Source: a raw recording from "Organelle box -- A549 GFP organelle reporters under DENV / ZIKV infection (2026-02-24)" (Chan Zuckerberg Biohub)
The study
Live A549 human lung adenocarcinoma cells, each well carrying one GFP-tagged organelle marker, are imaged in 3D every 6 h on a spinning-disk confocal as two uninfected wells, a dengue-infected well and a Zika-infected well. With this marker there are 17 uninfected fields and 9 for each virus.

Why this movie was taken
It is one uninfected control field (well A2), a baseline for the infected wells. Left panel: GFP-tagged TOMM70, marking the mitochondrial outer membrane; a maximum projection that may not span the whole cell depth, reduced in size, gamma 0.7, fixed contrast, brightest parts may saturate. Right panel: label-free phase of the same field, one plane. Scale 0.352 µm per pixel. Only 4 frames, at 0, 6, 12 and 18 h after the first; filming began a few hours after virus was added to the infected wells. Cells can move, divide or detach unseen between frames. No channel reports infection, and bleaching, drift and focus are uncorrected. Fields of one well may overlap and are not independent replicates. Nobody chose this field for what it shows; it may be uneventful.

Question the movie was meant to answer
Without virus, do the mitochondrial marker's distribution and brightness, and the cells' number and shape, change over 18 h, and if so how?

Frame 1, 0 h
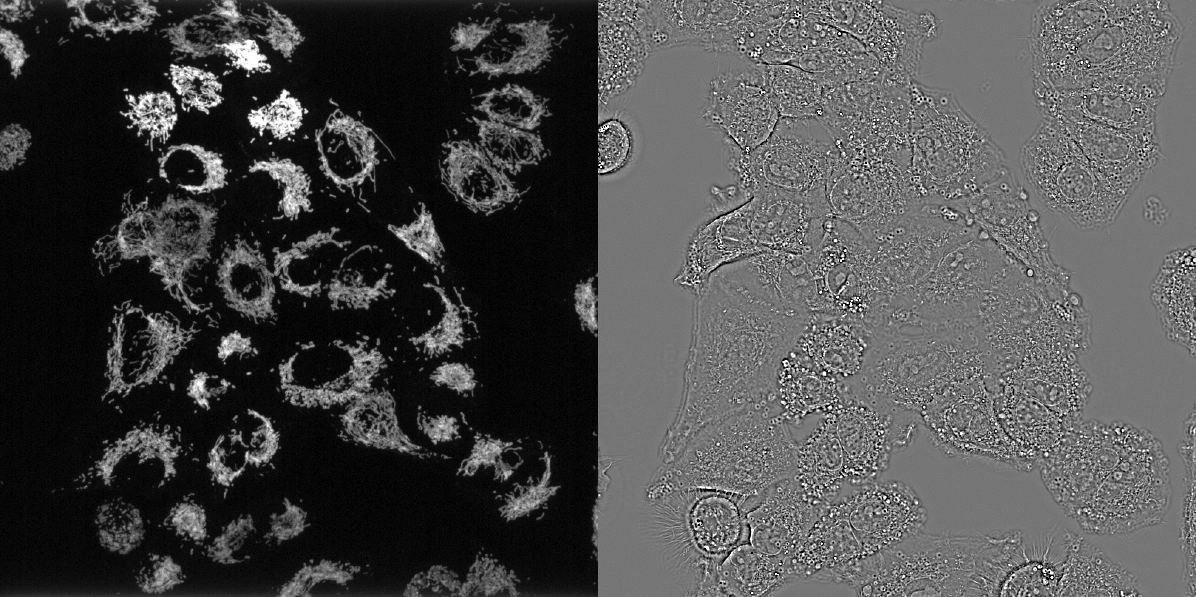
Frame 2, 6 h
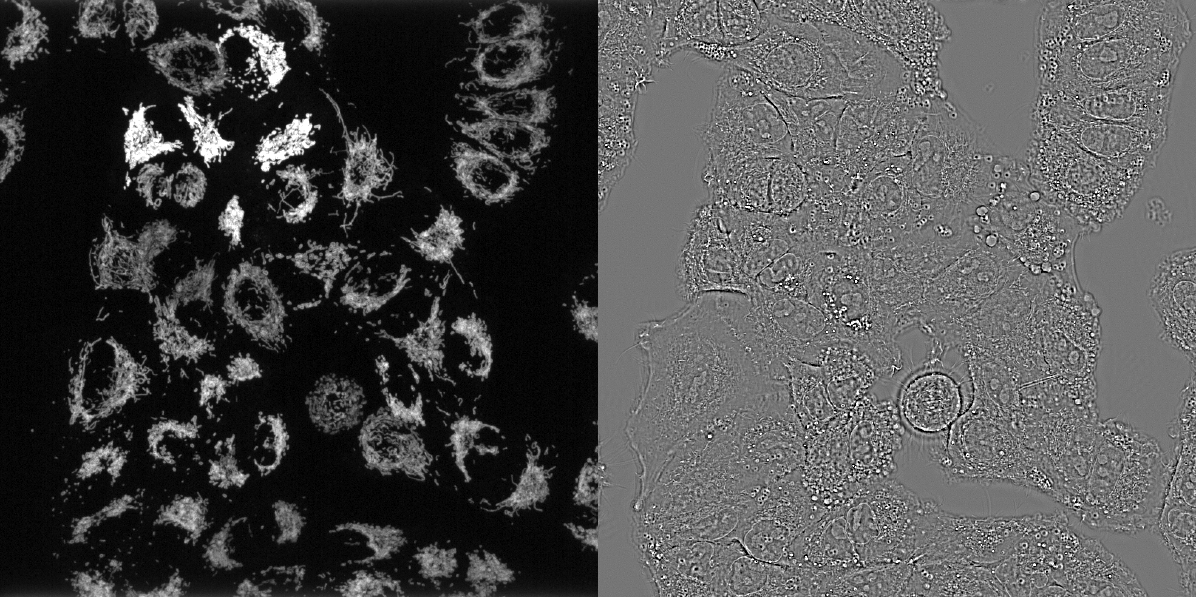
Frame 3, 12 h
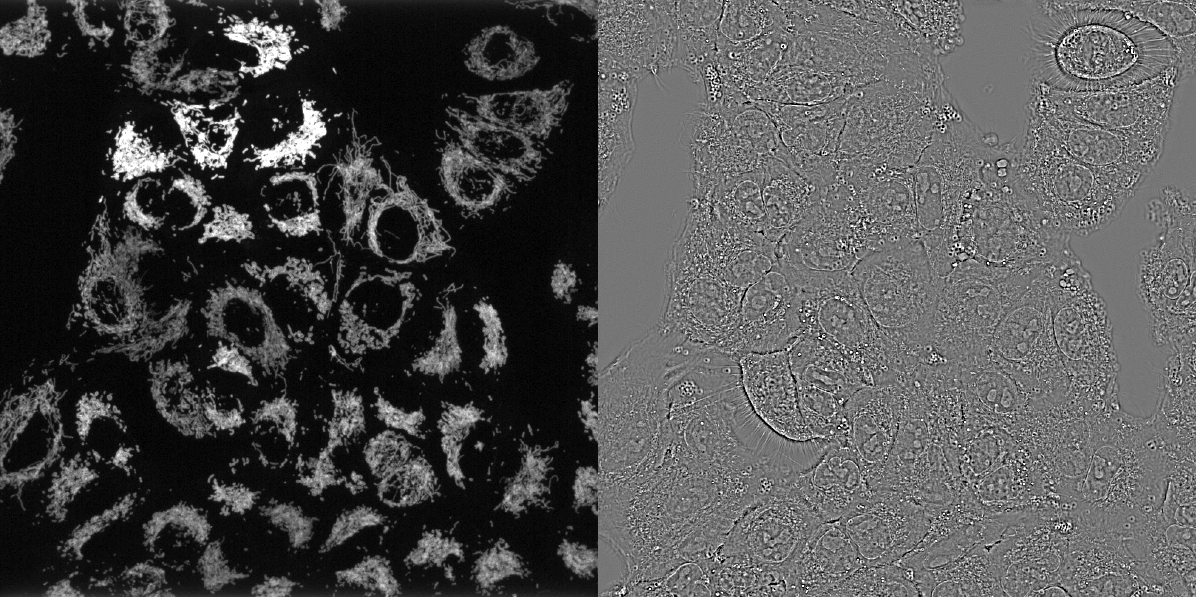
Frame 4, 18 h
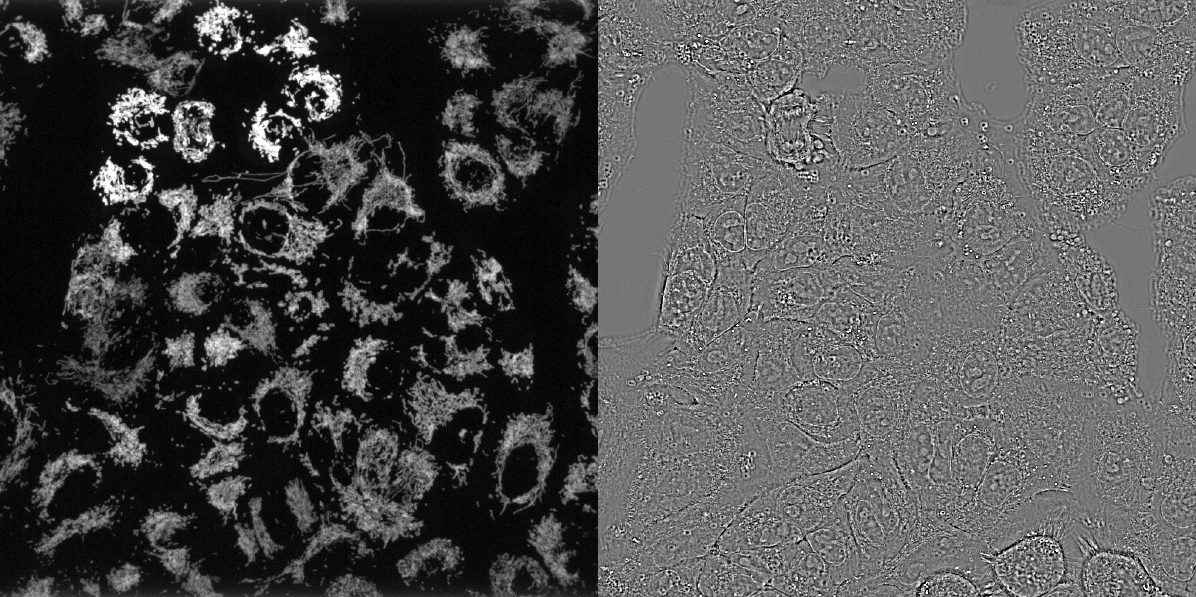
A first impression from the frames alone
All four bright cells appear to divide within one 6-h window, like a synchronous four-cell clone. Frames: four very bright cells stay four at 0, 6 and 12 h. At 18 h there are seven, made up of three neighbouring pairs near three of the old positions plus one cell caught in late anaphase or telophase near the fourth. Four mothers, each having divided or dividing, would give exactly this count. Known: sister and cousin cells often have correlated cycle lengths. Inference: the bright cells are probably two-generation descendants of one high-expressing founder and still share cell-cycle timing. Their compact, rounded networks at 0 h could mean they were newly born, which would make the cycle about one day or less. The earlier notes reported four to seven cells but not that every member divided together.

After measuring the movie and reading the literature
Four bright neighbouring cells divide close together
In one uninfected A549 field, four neighbouring cells with unusually bright mitochondria became six cells plus one caught dividing within the same six hours; they may be close relatives keeping similar time, but their ancestry was not observed.

What cannot be tested comes first. Four frames six hours apart show neither ancestry nor exact division times, and the nearest replicate test, other bright pairs, came out mixed.

Near the top of this uninfected island four cells have far brighter TOMM70-GFP than their neighbours. They are four at 0, 6 and 12 h. At 18 h there are seven: three pairs close to three earlier positions, and one cell with two parted chromatin plates in phase, in anaphase or early telophase. The first reader's count is right. So 4 of 4 members of this one group appear to divide or be dividing in one window; one division is seen, three are inferred.

GFP content is partial support. Mothers read 1482-1580 at 12 h and the six interphase cells 712-1265 at 18 h. But the unseparated anaphase cell reads only 893, and pair-to-mother ratios range from 1.06 to 1.57, so clipping, lost depth in the projection and segmentation limit this test. Those limits affect intensity; they could not create the extra cells, which are matched in phase. The 6-h sampling, however, hides how far apart the divisions were. At 0 h the four read 859-1177, like the later newborns, which suggests but does not prove that they were young.

Was it more than coincidence? Dim neighbours divided in other windows. Independent cells dividing at 15-30% per window would all share a window 0.2-2.4% of the time. Shared timing would give 8-49%, for scatter of 4 down to 1.5 h that I assumed rather than measured. The group was noticed because it was striking, and growth speeds up later in the uninfected fields, favouring the last window.

Elsewhere, none of five movies repeats a four-cell event. Of five bright pairs, two divide or enter mitosis in the same window, one in adjacent windows in a dengue well, one is discordant, and one does not divide. Two of four dividing pairs in step does not clearly beat chance.

The most likely explanation remains a small clone of one bright founder, still roughly in step (0.60), with a late rise in divisions as a likely contributor. The principle is established: cycle-length correlations reach second cousins in neuroblastoma cells, and are 0.73 for sisters and 0.34 for first cousins in colon cancer cells. The record has no paper. What is left as new is one unproven A549 example. The practical caution, for this field, is that its brightest cells may not be independent samples, and their number nearly doubled in one step.

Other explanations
1. General rise in divisions late in the movie (for example recovery from seeding or medium change). Segmented mitochondrial regions, a crude proxy for cells, pooled over four uninfected fields: 141, 146, 178, 220. All same-window bright groups fell in 12-18 h. Against: neighbours divide in other windows. Sole cause 0.18; likely contributes.
2. Chance plus selection of a striking group: 0.2-2.4% per group before selection. 0.12.
3. Immigration of one bright cell, or one mother undivided; the top pair is near the frame edge. Against: no interphase cell reads like a mother, and midpoints fit the mothers. Weakened as a rebuttal because the anaphase cell also reads low. 0.03.
4. High mitochondrial content speeds the cycle (PMC3001896, HeLa). GFP brightness mixes transgene level and mitochondrial mass; not separable here. 0.04 as main cause.
5. Contact or mechanical cue synchronising neighbours. Against: dim cells touching the group divided at other times. 0.03.
6. Display, drift, focus or splicing producing extra cells: phase and GFP agree and neighbours are continuous. <0.02 for the count. The 6-h sampling does make loose timing look synchronous.

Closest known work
Nearest: PMC7018508 (opened, passages), tracked neuroblastoma and mouse ES lineages; cycle-length correlations extend to second cousins and were not due to spatial inhomogeneity. Same principle; there the ancestry and 6-min division times are known. Left as new here: only one unproven A549 example.
PMC6299096 (opened, passages): colon cancer cells; intermitotic time correlation 0.73 for sisters, 0.34 for first cousins; similar sister fates not due to proximity.
PMC6039982 (opened, passages): toxin-exposed A549 pedigrees that appear symmetric; 19 h control doubling time. Cousin division timing not seen in the passages read.
PMC3001896 (opened, passages): HeLa daughters inheriting more mitochondria have shorter cycles; bears on rival 4.
PMC4274012 and PMC6418128 (not opened, abstracts only): daughters or sisters share reporter or transcription level, so brightness can hint at kinship.

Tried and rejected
GFP as a strict conservation test: failed as strict evidence, because the anaphase cell reads 0.60 of its mother and the left pair 1.57 (clipping, projection depth and watershed edges).
Bright groups as always synchronous: rejected by DENV_2 and the uninfected2_2 middle pair.
Template matching for overlap of main and uninfected1_3: best correlations 0.05-0.37, no overlap detected, but no positive control, so the two fields may not be independent.
Automatic whole-field counts: regions are fragments, used only as a growth proxy.
Not run: nuclear size of mothers against daughters in phase (the remaining call was kept for filing). Cannot be run here: lineage before 0 h, true division times, a division table for every dim cell, matched dim kin groups.
Searches for local division synchrony in culture found nothing closer.

